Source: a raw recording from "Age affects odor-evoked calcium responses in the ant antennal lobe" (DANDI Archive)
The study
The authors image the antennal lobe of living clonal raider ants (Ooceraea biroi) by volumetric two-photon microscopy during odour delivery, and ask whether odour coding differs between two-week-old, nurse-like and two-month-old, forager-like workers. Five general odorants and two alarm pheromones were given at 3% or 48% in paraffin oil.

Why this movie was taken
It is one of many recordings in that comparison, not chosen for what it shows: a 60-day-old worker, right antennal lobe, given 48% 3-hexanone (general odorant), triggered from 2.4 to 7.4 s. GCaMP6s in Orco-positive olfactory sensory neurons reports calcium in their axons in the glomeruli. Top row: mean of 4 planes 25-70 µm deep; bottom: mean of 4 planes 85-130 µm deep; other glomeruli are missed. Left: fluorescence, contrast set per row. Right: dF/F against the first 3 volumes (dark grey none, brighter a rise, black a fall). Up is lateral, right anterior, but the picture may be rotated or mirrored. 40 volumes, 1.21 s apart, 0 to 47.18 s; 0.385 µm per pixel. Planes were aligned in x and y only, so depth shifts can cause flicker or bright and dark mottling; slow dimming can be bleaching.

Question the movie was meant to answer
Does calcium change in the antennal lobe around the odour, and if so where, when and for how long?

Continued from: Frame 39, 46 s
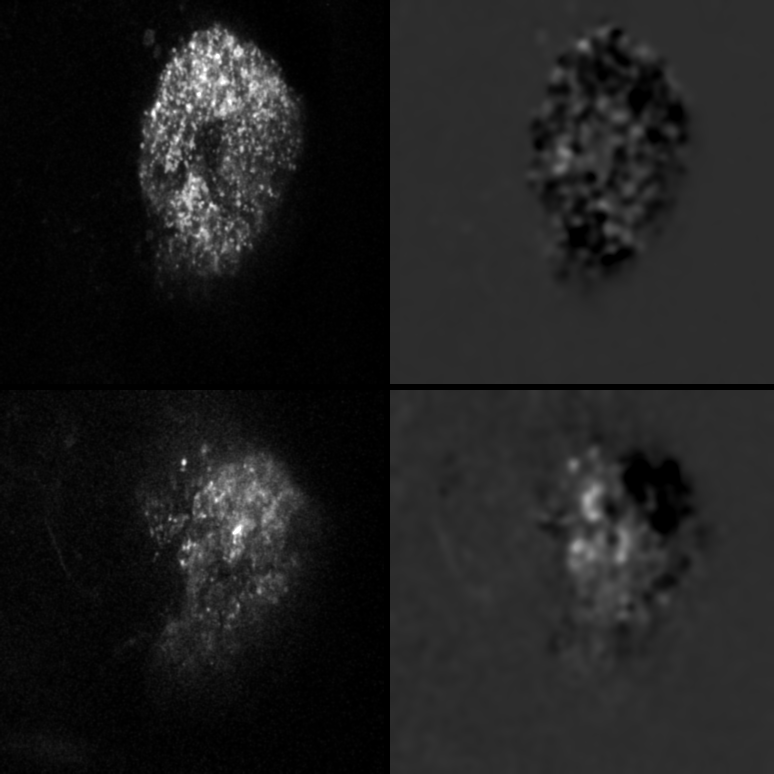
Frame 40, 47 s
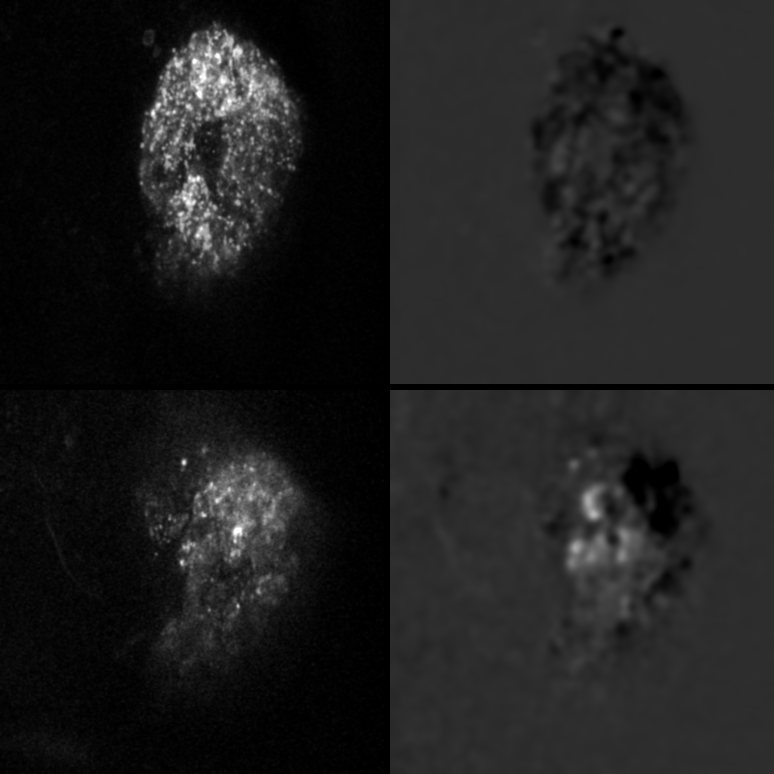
The shallow sensory terminals are back at or slightly below baseline almost 40 s after the trigger closed, so their responding glomerulus has very probably recovered. The mottling that returned at 46 s collapses within one volume, as the tissue moves back toward its baseline depth, and nothing like the compact patch of 19 s is left. The slight darkness that remains, about a tenth below rest, could be bleaching or incomplete realignment.

The deep terminals have not recovered fully. The flank crescent is still nearly half above rest, and the first and two-lobed sites by about a third. Movement makes their outlines unreliable, and the crescent curls round a dark hollow as displaced axons would. Yet the axon speckle now resembles that at 28 s more than that at 35 s, and against 28 s all these rises have shrunk, so falling calcium probably explains much of the loss. The darkening among the outer axons stays in place.

Overall, 3-hexanone probably drove about four deep glomeruli and one shallow one strongly enough to resolve, with a broader weak recruitment around the deep ones. Calcium outlasted the trigger by about 20 s in the shallow patch, by some 30 s in the weak surround and by longer in the strongest deep glomeruli.

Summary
Each olfactory sensory neuron generally uses one odorant receptor with Orco and sends its axon to a glomerulus shared with neurons of the same receptor, so an odour becomes a spatial pattern of calcium in axon terminals. Here GCaMP6s reports that input to the lobe, not the projection neurons' output.

At 0 s the terminals appeared to be at rest. After 3-hexanone was triggered at 2.4 s, one deep glomerulus-sized patch rose from about 4.8 s, and two more followed by 7 s. All peaked near 10 s. A side lobe of the third showed clearly by 10 to 11 s and peaked only near 18 s. A weaker rise spread over nearly half the labelled deep area. A shallow patch showed from about 7 s and stood out at 19 s. The flank patch fell first, to about half its peak by 20 s, then held; the first and two-lobed patches declined from about 19 s. The lobe shifted in depth at 29 s and partly back around 39 s. At 47 s reduced rises remained at the strong deep sites, while the weak surround and the shallow terminals were near baseline.

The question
Largely answered for where and when, partly for how long. Calcium very probably rose in three deep patches, first detected at 4.8 to 7 s, in a slower side lobe that is probably a fourth glomerulus, and in one shallow patch at the lobe's edge, with broad weaker recruitment around the deep ones. The frames at 8 and 19 s show this best, because the patches stay in place and brighten in raw GCaMP6s too. The shallow rise was nearly gone by 28 s and the weak surround by about 40 s. The strong deep patches decayed over tens of seconds; comparing moments at similar depth (28, 40 and 47 s) shows them still falling, so their end was not reached.

In a second ketone recording of this ant, the first deep patch and the shallow patch rose again, while the flank and two-lobed sites rose only weakly. With 4-methyl-3-heptanone, neither the first nor the shallow patch rose. That supports odour selectivity for those two. Without a solvent control, and with unimaged glomeruli, the full map cannot be judged.

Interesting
1. Calcium outlasted the trigger by 20 to 40 s. Ketone may linger around the sensilla, the neurons may keep firing, as fly sensory neurons do after intense pulses [PMC4994068], or stores in the terminals may release calcium, as in flies after 5 s odours [PMC3226658]. I am sure of the persistence but not its cause. Recording from sensilla with a photoionisation detector, and blocking store release, would separate these.

2. The side lobe lagged its neighbours by about 8 s and kept climbing while they declined. A neighbouring glomerulus with a slower receptor is likely, as it barely changed in the depth shift at 19 s. The order of the three early patches is less sure, because they joined within two or three volumes. Faster imaging across repeated doses would test both.

3. Fluorescence among the outer deep axons fell to about a third below rest by 47 s. The same site also darkened in the second ketone recording and with 4-methyl-3-heptanone, so drift or bleaching is likelier than inhibition by the ketone. A calcium-insensitive second fluorophore and solvent-only trials would settle it.

